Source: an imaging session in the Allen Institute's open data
# A motor cortex neuron that earned water without getting better at it

In this session one neuron in a mouse's motor cortex controlled a water spout. Minutes before the task it was almost silent. From the first trial it fired in large bursts, which helped win 62 rewards in 88 attempts. Yet over 21 minutes the bursts grew neither larger nor more frequent. The cell's most sustained firing came between trials, where it earned nothing and held up the next chance to drink.

Its neighbours suggest why a cell can look so capable without improving. One went quiet when the task began, another switched on, and a third was most active in the pause after a reward. This patch of cortex seems to have followed the animal's changing state, and the spout may have been harnessed to a cell that one such state already recruited. The session had a further peculiarity: every trial was followed by a pulse of blue light, whose purpose the records do not give.

## The circuit and the experiment

Layer 2/3 of motor cortex is a network of interconnected excitatory neurons that combines sensory, thalamic and frontal input and passes the result to the output cells below. A brain–computer interface tests how flexible this network is by making reward depend on one chosen cell, the conditioned neuron. In published work on this task, mice typically improve within tens of trials. The conditioned neuron's activity roughly doubles by trial 40, while most of its neighbours change little (Daie and colleagues, bioRxiv preprint, 2026).

Here a five-month-old female mouse sat head-fixed in a tube. Her excitatory neurons made the calcium indicator GCaMP6s, and 24 hand-picked cells were followed about 19 times a second, 125 µm deep in primary motor cortex. Activity is given as ΔF/F, the rise in fluorescence relative to baseline, so that 1 means a doubling. A "burst" is a rise above 1, and a cell is "active" while above that level.

After a start cue, the spout stepped towards the mouth whenever the conditioned neuron was brighter than a fixed threshold, and stepped faster the brighter it was. Eleven or twelve steps, about 6 mm, within 10 seconds brought water within reach. The next trial could not begin until the cell had been quiet for half a second. A rest period of three and a half minutes preceded the task.

The blue light came straight after a miss, or two seconds after a reward, and lasted 0.9 to 6.2 seconds. The detector was blind during each pulse, and the image needed up to a second to settle, so about a quarter of the task is unseen. All measurements below come from this one session in one mouse.

## 1. Single bursts won most of the rewards

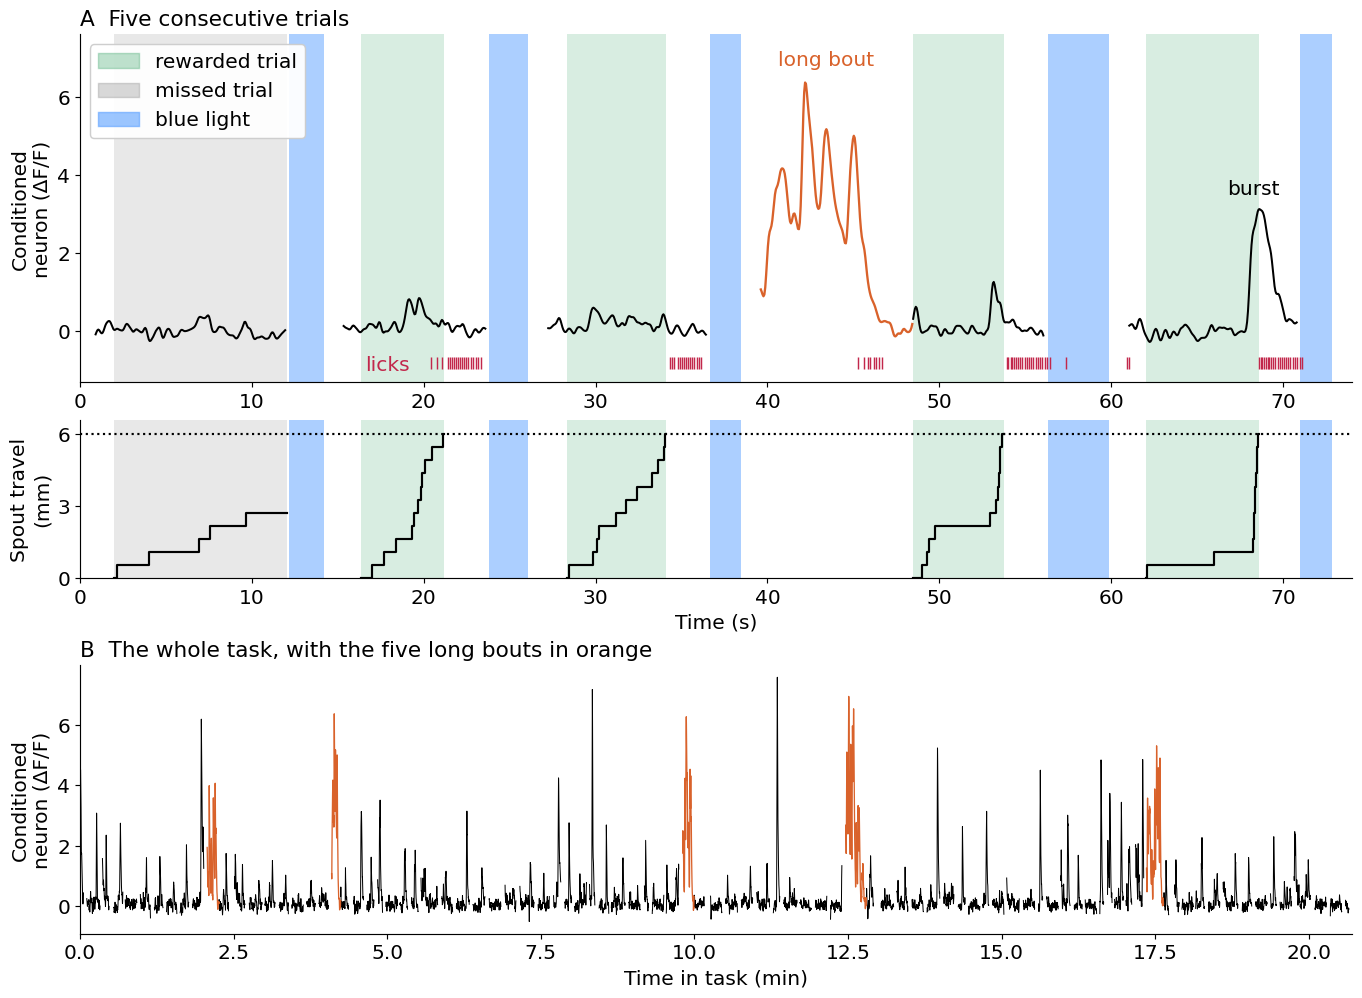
The spout moved in two ways, both visible in panel A. It crept forward a step at a time, and it lunged when the conditioned neuron burst. A burst occurred in 53 of the 62 rewarded trials and in only 3 of the 26 misses. A typical burst peaked at 1.9 ΔF/F, lasted 1.3 seconds and brought the spout home 0.75 seconds after it began. Two thirds of the journey usually fell in the last second. The mouse was ready, and licked a median of 0.1 seconds after the spout arrived.

The creep owed much less to the neuron. A third of all steps occurred with no clear calcium event nearby. The threshold lay so close to baseline that measurement noise alone would yield about four steps in 10 seconds. But creep was seldom enough: the cell's activity at rest, played through the same rule, would have won only about 12–16% of trials, against the 70% achieved. That advantage came from more firing and not from better timing, since ten seconds taken at random from anywhere in the task would also have won about 70%.

The neuron therefore did the work, in a way close to all-or-none. The likely cellular basis is a brief volley of spikes, which the slow indicator stretches into a signal long enough to carry the spout the rest of the way.

## 2. The cell's longest firing came when it could earn nothing

Five times, spread across the session, the conditioned neuron entered a different mode (orange in the figure above). It fired in bouts lasting at least 6 to 17 seconds, with repeated surges about 1.9 seconds apart and peaks of 4 to 7 ΔF/F. All five played out between trials. They stretched the usual 2.2-second wait after the light to between 10 and 21 seconds, and cost the mouse about a minute in all.

These five pauses made up 7% of the visible session but held 43% of the cell's active time. All 88 trials together held 27%. The rules push any long bout into a pause, because a burst ends a trial but prolongs the wait. Still, new bursts began about as often in the last moments before the cue, roughly seven a minute, as during trials. The cell showed no sign of saving its firing for when firing paid.

The blue light is the obvious trigger, and the timing argues against it. In four of the five cases (panel A shows the exception) the cell was already firing just before the light came on, which was true before only 2 of the other 82 pulses. Brain movement is not the cause either. The image was steadier during bouts than during other pauses, with a median displacement of 0.2 µm against 0.4 µm. Nor did the whole field light up. The shared background, meaning the average of twelve nearly silent cells, stood at 0.09 during bouts, between its levels in ordinary pauses (0.07) and in trials (0.12).

A bout thus reflects selective drive to a few cells. A guess is that the neuron belongs to some posture or repeated action that the mouse sometimes kept up for many seconds. Water may usually have cut it short, although three bouts were under way while she drank. Four bouts ended with a few contacts on the spout, which hints at a change of behaviour, but no video was available to check.

## 3. Practice brought no improvement

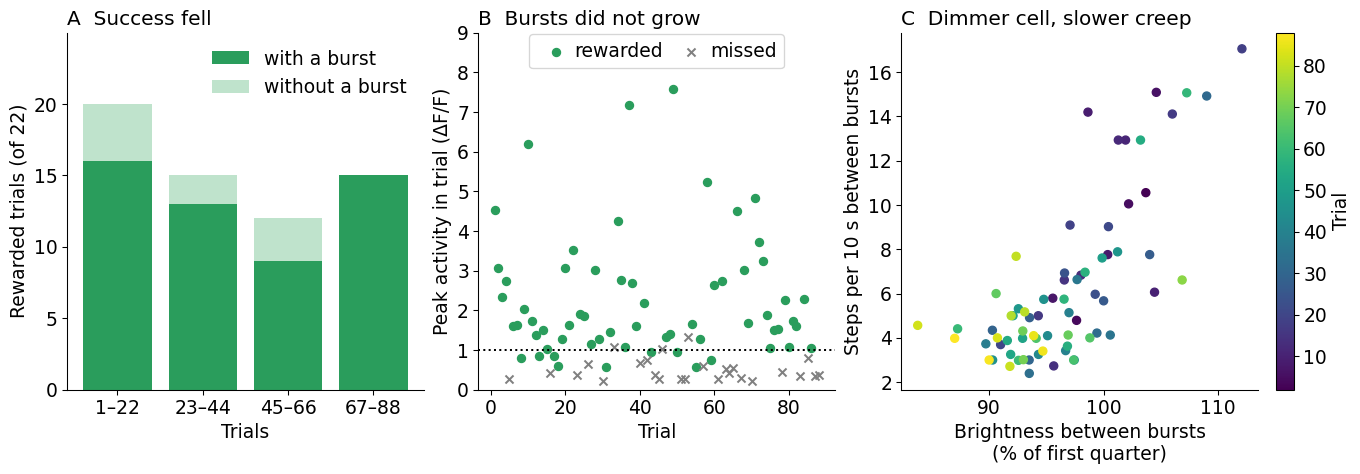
The mouse won 20, 15, 12 and 15 of the 22 trials in successive quarters of the session. Her best quarter was her first. The conditioned neuron burst in 16, 14, 11 and 15 trials, and the median burst measured 1.9, 1.9, 1.7 and 1.7 ΔF/F. Neither measure had a reliable trend. Mean activity during trials did not rise over the first 40 trials, the period in which other mice learn. Late successes were somewhat quicker than early ones, 4.2 against 5.6 seconds, but that difference was within chance.

It would be equally wrong to conclude that the neuron got worse. The whole field dimmed by about 7%, through bleaching or slight drift, while the threshold stayed put. Creep slowed from 8.9 to 4.7 steps per 10 seconds, and it tracked the cell's brightness between bursts from trial to trial (rank correlation 0.67, panel C). Four rewards in the first quarter needed no full burst; in the last quarter every reward did.

Dimming explains only part of the decline, however. Restoring the lost brightness would have rescued an estimated 4 of the 26 misses. Most misses were trials in which the neuron never fired strongly. Thirst seems to have held up, since in every quarter the mouse took her rewards promptly and licked about eight times a second.

One plausible reason for the flat course is that there was little to teach. The mouse won nine of her first ten trials, and a third of the session's spout steps told her little about what the cell was doing. The blue light is another candidate, taken up below.

## 4. The large change came at the start, and went both ways

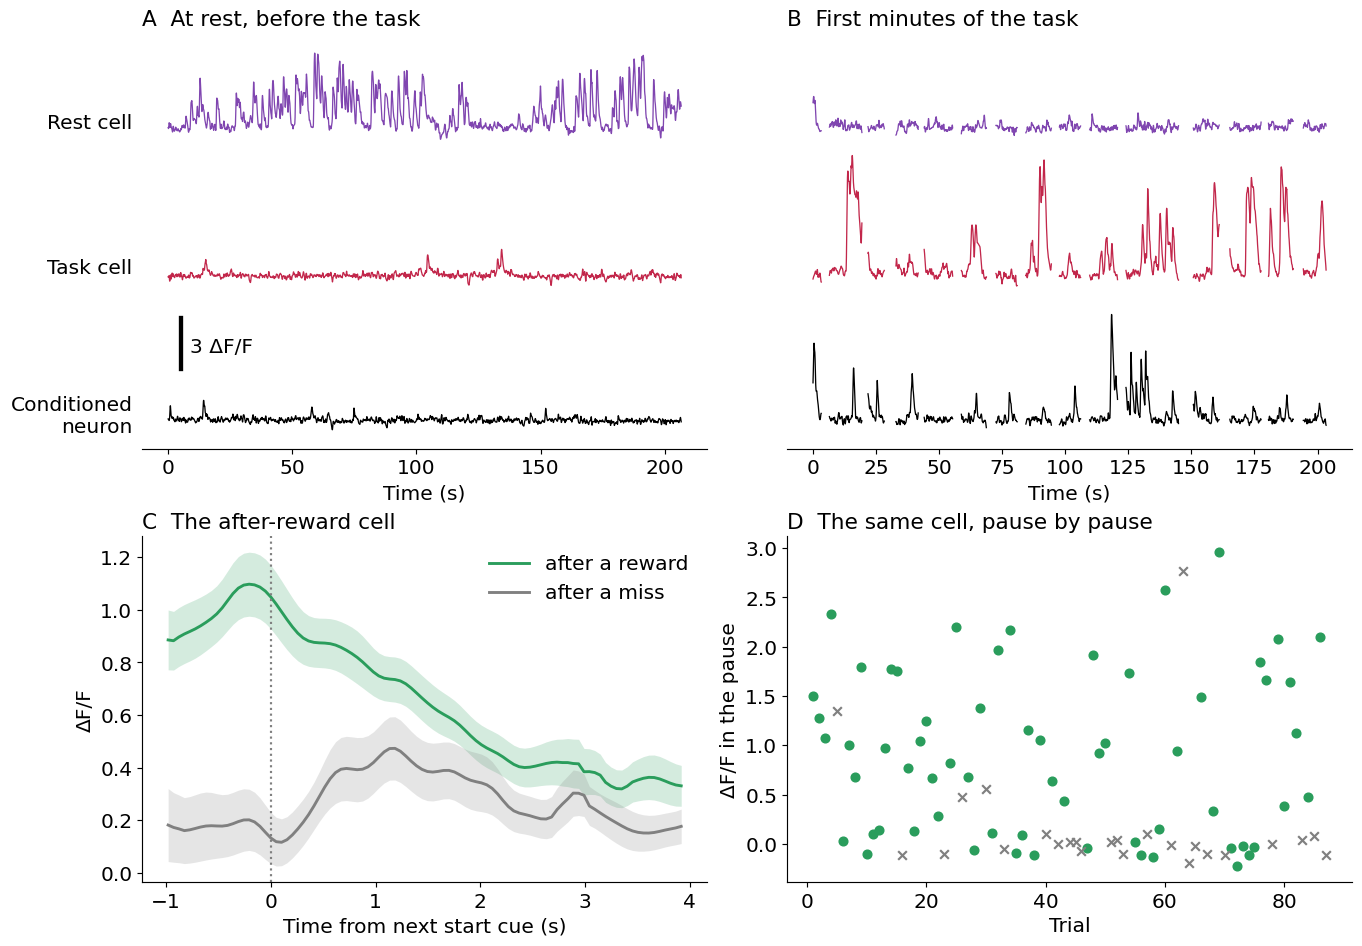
The conditioned neuron burst once in the whole rest period, about 0.3 times a minute. During trials it burst 5.7 times a minute, beginning on the very first trial, before any reward in this session could have shaped it.

Two neighbours changed just as abruptly (panels A and B). A "task cell" was active for less than 1% of the rest period and for 26% of the task. A "rest cell" did the opposite. It fired in long trains for 39% of the rest period, then for under 1% of the task's first three and a half minutes. It later recovered a little, to about 8% in the second half, and it joined the conditioned neuron in the last three of the five long bouts.

Opposite changes in cells of the same field cannot come from a general shift in brightness. The light is also an unlikely cause for these two neighbours. Just before the task came a short recording with six detector blackouts, apparently a test of the light. In its 38 usable seconds the rest cell was still active 31% of the time and the task cell not at all, although the conditioned neuron did burst after one pulse.

The probable cause is the shift from quiet waking to alert, active behaviour. Even before the task, the rest cell was active 49% of the time while the brain lay still, and only 5% during spells when it shifted, presumably as the mouse moved. The conditioned neuron stayed quiet in both, so those movements were not enough to recruit it. In deeper layers of motor cortex, movement is known to silence some neurons by calming their voltage fluctuations, while exciting others through input that depends on noradrenaline (Schiemann and colleagues, Cell Reports, 2015). Something similar may happen here. A strategy carried over from earlier days is also possible, since the mouse's training history is unknown. Either way, a simple comparison of rest with task would have mistaken this switch for learning within the session.

## 5. The start cue stirred the field but passed the conditioned neuron by

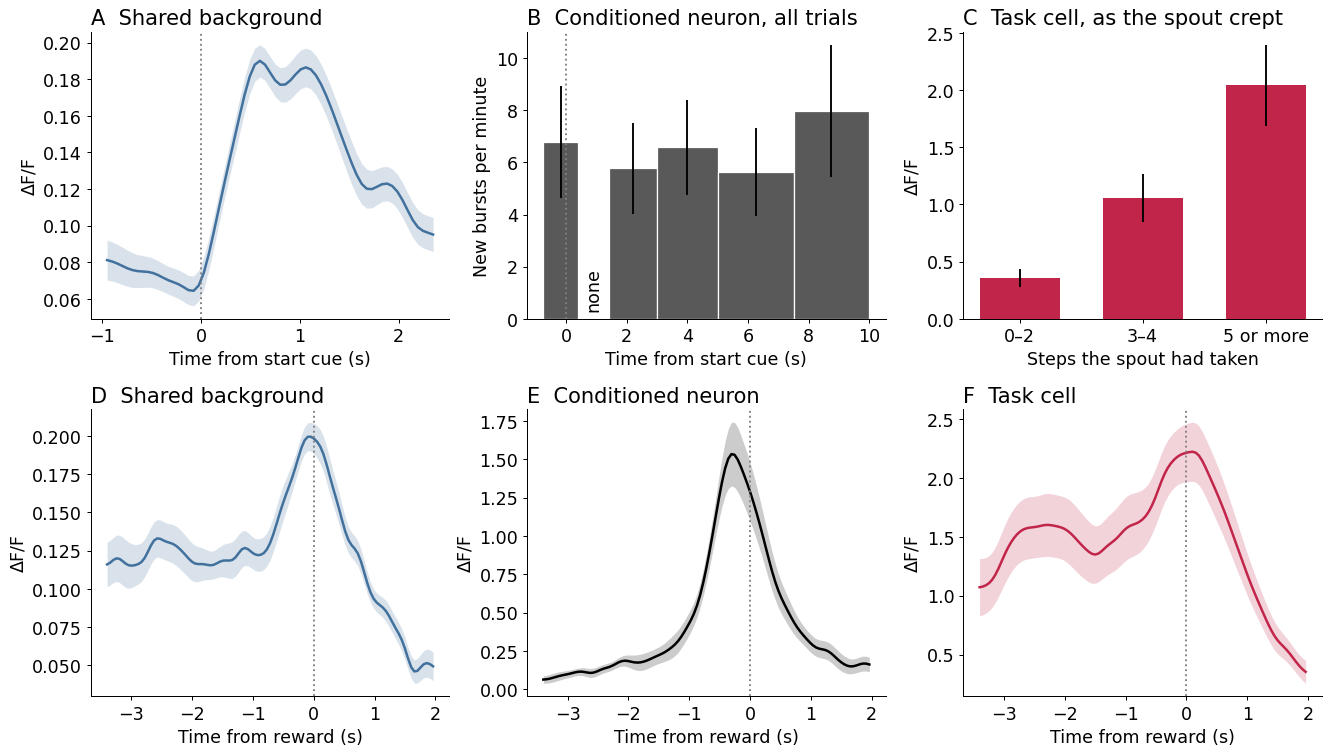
The figure shows averages and standard errors; except in panel B, they come from trials longer than 2.5 seconds, in which cue and reward can be told apart. Trials opened with a wave of activity (panel A). The shared background rose by 0.11 ΔF/F, peaking about 0.6 seconds after the cue, and 15 of the 24 cells brightened more than at random times. The wave did not habituate: it measured 0.10, 0.11, 0.13 and 0.09 across the session. It was not reliably larger before successes than before misses.

Most of this response was shared across the field. Only a handful of cells rose reliably beyond the background, and by less than 0.2. The wave probably comes largely from neuropil, the mesh of axons and dendrites around each cell body, signalling the sound, the withdrawal of the spout and the mouse's reaction to them. It was just as clear when the brain lay still.

The conditioned neuron did not ride this wave, which may reflect how it was picked: in the published task, cells are chosen for weak cue responses. Across all trials, none of its bursts began between 0.4 and 1.4 seconds after the cue, where about eight would have been expected (panel B). Before and after this gap, bursts came at a nearly constant rate, about six a minute, however long the mouse had waited. Ten trials were won within 1.5 seconds, but in most of them the cell had begun to rise before the cue sounded. The drive that won rewards looks self-generated and loosely timed. Perhaps the mouse's first reaction to the cue briefly competes with it.

## 6. A few cells kept the bursts company, and drinking quieted them

The task cell grew more active as the spout crept closer (panel C). Before any burst in the conditioned neuron, it averaged 0.4 ΔF/F when the spout had taken up to two steps, 1.1 at three or four, and 2.0 at five or more. Time spent waiting did not explain this rise, which also appeared in missed trials.

The task cell also sometimes foreshadowed the conditioned neuron. From 2.5 to 0.5 seconds before a burst it averaged 1.3 ΔF/F, against 0.7 at the same point in other trials, or 0.9 with the spout equally close. The background showed no such lead. The link was loose, though. Only about a third of these bursts had the task cell active beforehand. And only 38% of the task cell's own bursts during trials were accompanied, or followed within three seconds, by one in the conditioned neuron, against about 27% by chance. A second neighbour fired along with the bursts, reaching 0.8 against its usual 0.2. Neither was a copy of the conditioned neuron's signal, as their overall correlations with it were only 0.11 and 0.19.

This activity shut down during drinking (panels D to F). Within two seconds of reward, with the tongue still going at about seven licks a second, the task cell fell from 2.1 to 0.5. From equally high levels in mid-trial it fell only to 1.8. The background dropped 0.07 below its mid-trial level. No cell was reliably excited during sustained licking.

These cells therefore seem tied to getting water and not to consuming it. The task cell might follow the mouse's effort, her expectation or her sensing of the approaching spout. A shared input, sometimes strong enough to recruit the conditioned neuron, would explain the pattern without any direct connection between them. Much of the sample took little part: thirteen of the 24 cells had six or fewer bursts in the whole task.

## 7. One cell marked the pause after a reward

An "after-reward cell" distinguished the pauses that followed success from those that followed failure (panels C and D of the figure in section 4). About six seconds after water it averaged 0.90 ΔF/F, against 0.18 in the same part of the pause after a miss. It exceeded 0.5 after 37 of 62 rewards and after only 3 of 25 misses. The difference held in both halves of the session and lasted through the first second of the next trial.

This was not the fading tail of a response to licking. The cell rose briefly with the first licks, from 0.14 to 0.65, fell back to 0.26 during sustained drinking, and climbed again afterwards. It was just as active in the 40 rewarded pauses in which licking had stopped at least a second earlier. Blue light preceded both kinds of pause.

Such a signal could tell the circuit that its last attempt had worked. But success was no likelier after a reward than after a miss (69% against 72%). The cell also fired at rest, with no rewards on offer, where it was active 24% of the time while the brain shifted and 3% while it lay still. It may instead follow a movement, such as swallowing or settling after a drink, or the nearness of the spout, which stayed forward until the next trial. Another cell was more active just before trials that would be missed (0.23 against 0.08), in both halves of the session. That remains a lead only, because the 24 cells together did not convincingly predict the coming outcome.

## What the blue light may have done

Each pulse lasted one fifth of the light-free time in the previous cycle of trial and pause, which added up to a little over three minutes of light. The rule looks designed to hold a dose steady. The pulses left little immediate trace. Their length predicted neither the next trial's outcome nor, reliably, any single cell's activity a second or two later, although the background was marginally lower after longer pulses.

Blue light at a similar duty cycle has been used in visual cortex to switch on an inhibitor of CaMKII, an enzyme needed for strengthening synapses (Widmer, O'Toole and Keller, eLife, 2022). This mouse had received two brain injections whose contents are not recorded. It is tempting to guess that the light was meant to block plasticity, and a circuit that switches state but does not improve would fit that guess. So would a control animal given an easy task. With no light-free trials, this session cannot separate the two. It does show that a motor cortex neuron can win far more rewards than its resting activity predicts, using bursts that are present from the first trial and are not reserved for trials.

